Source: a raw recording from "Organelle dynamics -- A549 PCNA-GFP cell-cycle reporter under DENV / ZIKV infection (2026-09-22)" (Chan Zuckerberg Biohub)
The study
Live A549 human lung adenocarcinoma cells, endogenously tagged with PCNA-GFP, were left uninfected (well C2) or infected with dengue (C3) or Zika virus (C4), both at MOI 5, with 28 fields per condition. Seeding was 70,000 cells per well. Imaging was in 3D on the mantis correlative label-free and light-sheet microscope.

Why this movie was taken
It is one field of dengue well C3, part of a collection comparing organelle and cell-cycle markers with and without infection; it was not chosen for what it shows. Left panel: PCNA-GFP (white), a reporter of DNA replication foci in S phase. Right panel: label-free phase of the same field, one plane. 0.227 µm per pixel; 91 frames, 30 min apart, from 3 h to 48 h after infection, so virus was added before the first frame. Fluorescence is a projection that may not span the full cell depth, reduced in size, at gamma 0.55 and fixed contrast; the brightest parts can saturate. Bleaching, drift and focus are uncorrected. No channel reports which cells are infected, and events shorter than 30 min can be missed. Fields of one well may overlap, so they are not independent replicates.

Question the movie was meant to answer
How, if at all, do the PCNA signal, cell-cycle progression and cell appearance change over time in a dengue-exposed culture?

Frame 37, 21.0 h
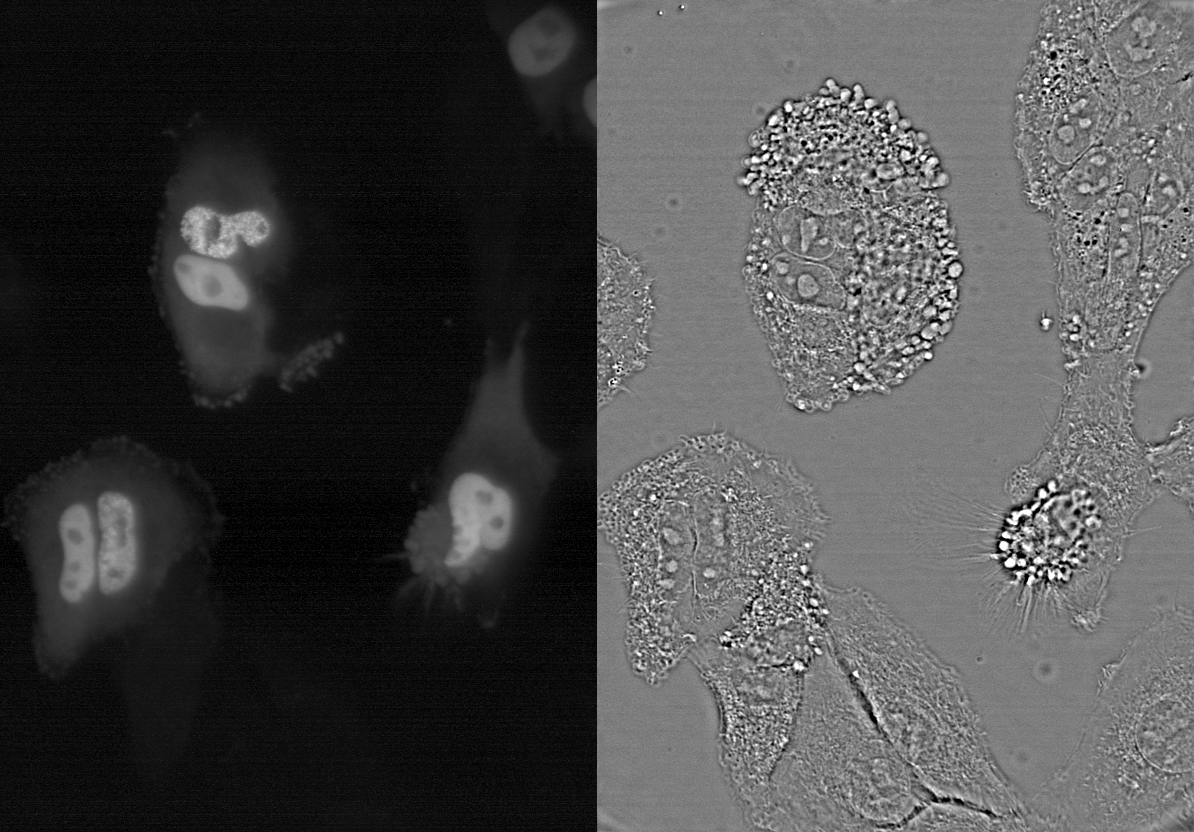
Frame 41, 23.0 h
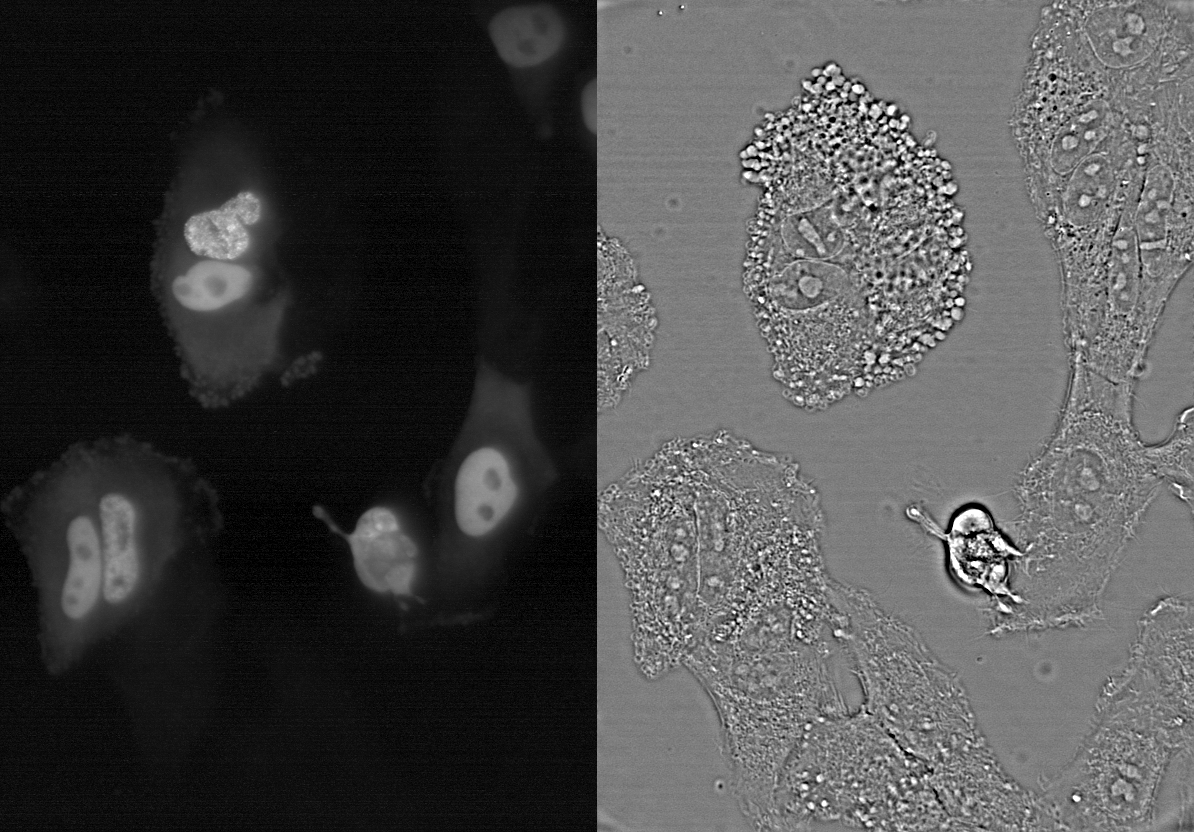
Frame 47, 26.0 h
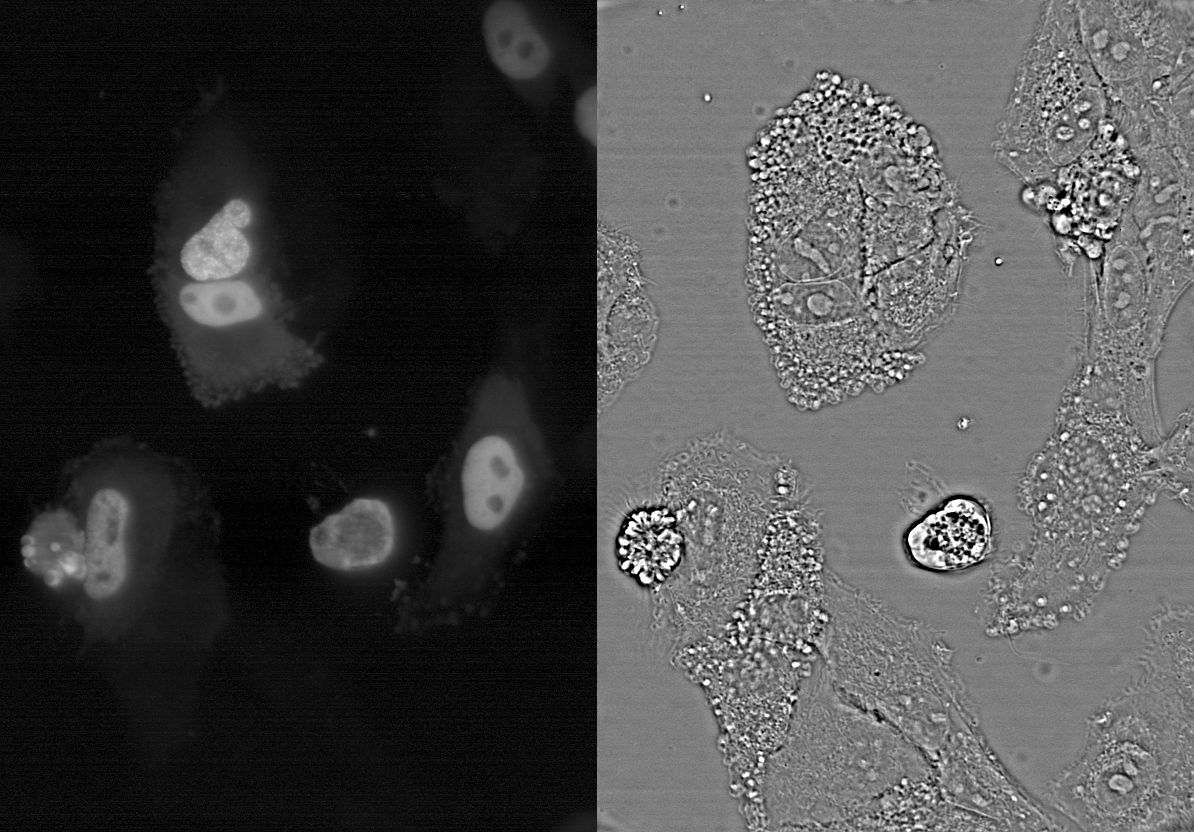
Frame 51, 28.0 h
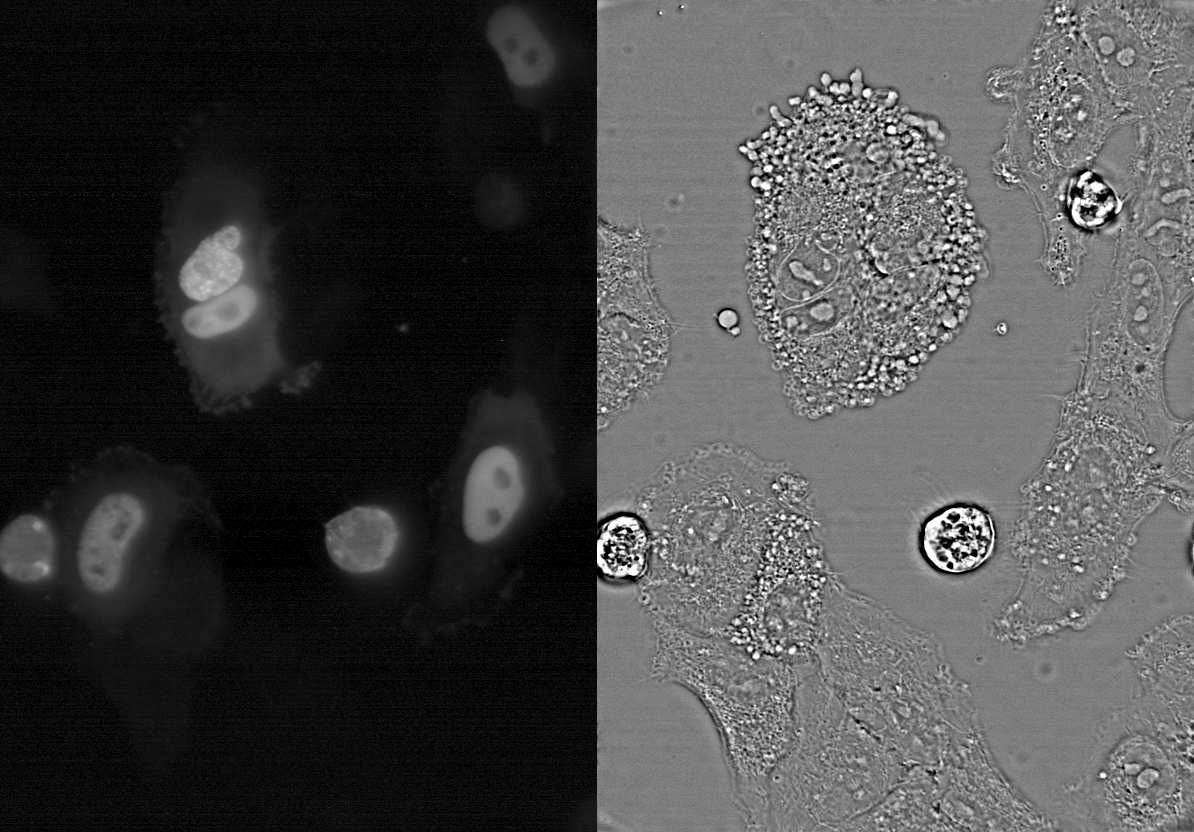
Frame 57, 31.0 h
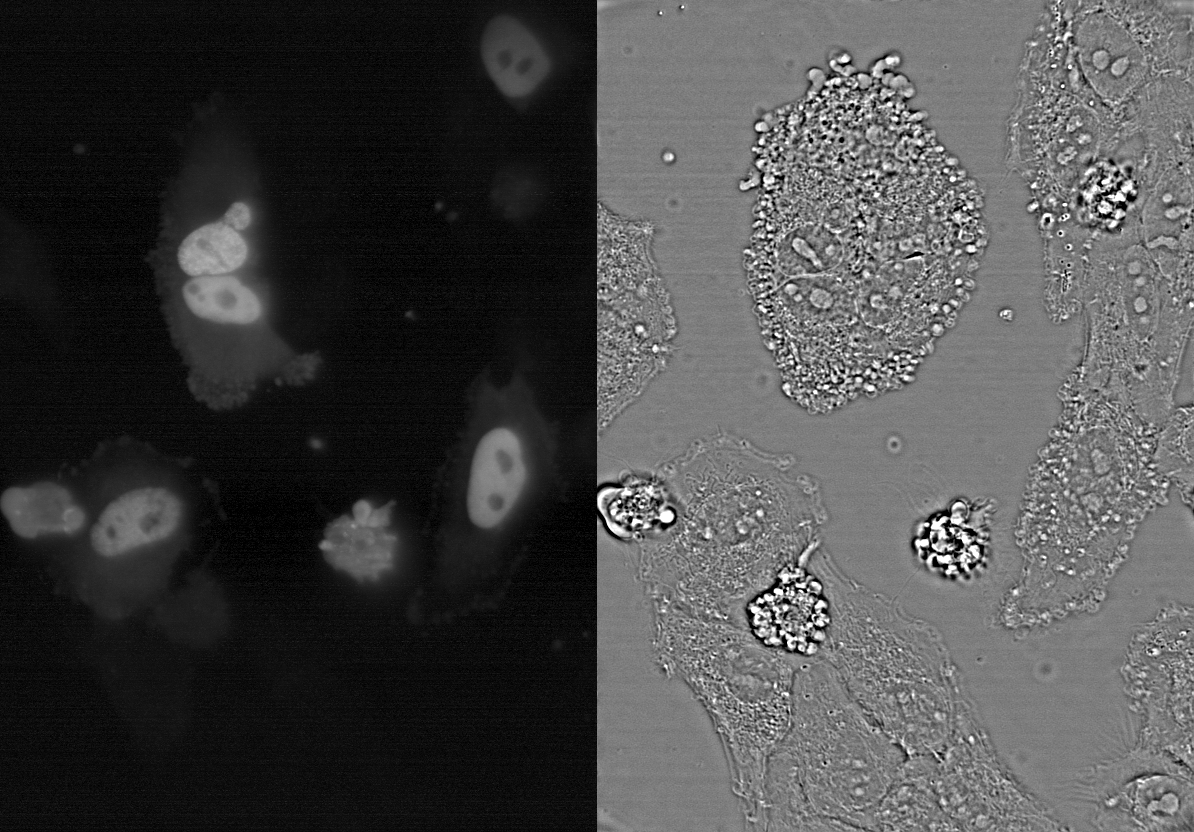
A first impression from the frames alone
S phase that fades out without a late-S pattern, then death without mitosis. Seen: the nucleus is smooth at 18.0 h and holds very coarse, bright PCNA clusters at 18.5-19.5 h. These become a fine mesh by 23 h, then a weak mottle from about 28 h until the nucleus crumples at about 41 h. Known: S phase normally starts with many fine foci and ends with few large ones, and the mothers in this same field showed that normal ending at 4-8 h. Inference: the sequence looks almost reversed, as if an abnormal burst of clustered clamp loading was followed by stalled, under-replicated or dying-down forks. Bleaching cannot by itself explain the change in pattern.

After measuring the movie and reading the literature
DNA copying starts normally but never finishes
In a dengue-exposed culture, a newly divided cell began copying its DNA with the same coarse bright pattern that uninfected cells show, but the signal faded within about eight hours to a weak mottle, never reached the normal end pattern, and the cell died without dividing.

First, what could not be tested: DNA content, EdU, damage markers, viral antigen and the 3D stack. So incomplete replication and a viral cause are inferences.

A cell copying its DNA passes through recognisable PCNA patterns. The first reader saw a dengue-exposed daughter nucleus go from coarse clusters to fine mesh to weak mottle and called it almost reversed. The sequence is real, but its first half is ordinary. Uninfected cells of the same line also open with coarse bright clusters, become a fine mesh, and only then develop large late foci before turning smooth. Focus contrast in one mock nucleus went 0.82, 0.49, 1.34, then 0.22 over about 17 h. The dengue nucleus began alike, 0.81 falling to 0.37, then dropped to 0.26 by 26.5 h and stayed at 0.22-0.27 (G1 baseline 0.20) until it collapsed at about 41 h. The abnormal part is the missing second half. Weak S-like texture persisted, so stalled or very slow replication fits better than a clean stop.

Mock nuclei gave the late rise in 10 of 11 followed entries; the eleventh was cut short. Of dengue entries at 17 h or later, 0 of 5 showed it, but only two were followed long enough, both in this field. One of the other three died 10.5 h after entry, and two were at an image edge. In dengue wells, 9 of 9 nuclei in S at the start or entering by about 6 h finished.

Evidence against a general viral effect: in the Zika field 4 of 5 S phases reached the late rise, one starting at 19 h. The second failed dengue nucleus and the failed Zika nucleus did not die in the movie, so death is not a regular sequel. The main cell's sister, which never entered S, died at about the same time, so general decline is a serious rival.

Bleaching and focus are poor explanations: contrast is normalised within the nucleus and the sister stayed sharp. The projection could hide or blur foci in a rounding nucleus; mock and Zika late foci show well in the same projection, but only the 3D data can exclude it.

The nearest opened work is low-dose hydroxyurea holding PCNA in an early-like state (PMC3447815). Dengue's repression of host translation in A549 (PMC5225315) is a candidate cause, untested here. What is new is only the live sequence in a dengue-exposed cell. Scoring every S entry in all 28 fields per condition, with an infection marker, would settle it.

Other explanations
Shares overlap.
(1) Abnormal clustered clamp loading or reversed S phase: rejected for the start, as mock nuclei open the same way; under 5%.
(2) Checkpoint or fork stalling from DNA damage or nucleotide shortage: about 30%, a subtype of the best explanation. For: low-dose hydroxyurea holds PCNA early-like without late foci (PMC3447815). Not testable here.
(3) A cell already declining towards death that happened to be in S: about 25%. For: it dies, and its sister, which never entered S, dies at about the same time. Against: most contrast was lost some 14 h before collapse, and the second failed nucleus did not die.
(4) Projection or thickness effect: about 10%. The nucleus rounds and buckles, which can blur foci, and the projection may omit planes. Against: mock and Zika late foci are bright and last hours in the same projection. Needs the 3D stack.
(5) Bleaching or focus: under 3%.
(6) Unusual or light-damaged cell: about 15%. Mock cells under the same imaging finish S, but there is only one well per condition.

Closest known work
Nearest opened: PMC3447815 (passages), live PCNA imaging in HeLa; low-dose hydroxyurea blocks mid/late foci and cells look early-S for about 15 h. Same readout and kind of arrest; differs in being a drug, in HeLa, and those cells eventually finished. PMC5225315 (passages): dengue represses host translation, including in A549, and Zika does too; no S-phase or PCNA tracking in the passages read.
PMC9093132 (passages): Zika in neural progenitors, DNA damage and unscheduled mitosis; a different outcome.
Abstracts only: PMC9469085 (Neospora S-phase arrest with PCNA substages); PMC9235186 (picornavirus raises the S fraction); PMC5966567 (Japanese encephalitis virus, a flavivirus, G1 arrest and CHK2); PMC11765805 (hydroxyurea rapidly removes PCNA from forks).
What is left as new: the live single-nucleus sequence of a normal early pattern, fade and no late pattern in a dengue-exposed culture. Not a new kind of event.

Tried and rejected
Reversed S phase: rejected by the mock fields. Bleaching, defocus, saturation, repeated frames: checked and rejected. Automated dengue counting was weak: main track 6 (0.94); C_3_0106 track 11 (1.08; at the edge, may have switched nuclei); C_3_0106 track 15 (1.37; a dead condensed cell, discarded). The other dengue cases rest on viewed frames and seeded propagation. Absolute intensity was not used, because of bleaching and the label leak. The rise of the left nucleus of the left pair after frame 45 is its death, not S phase. Dropped from my first draft: that failed cells generally die, and that the two other dengue fields confirm the effect.

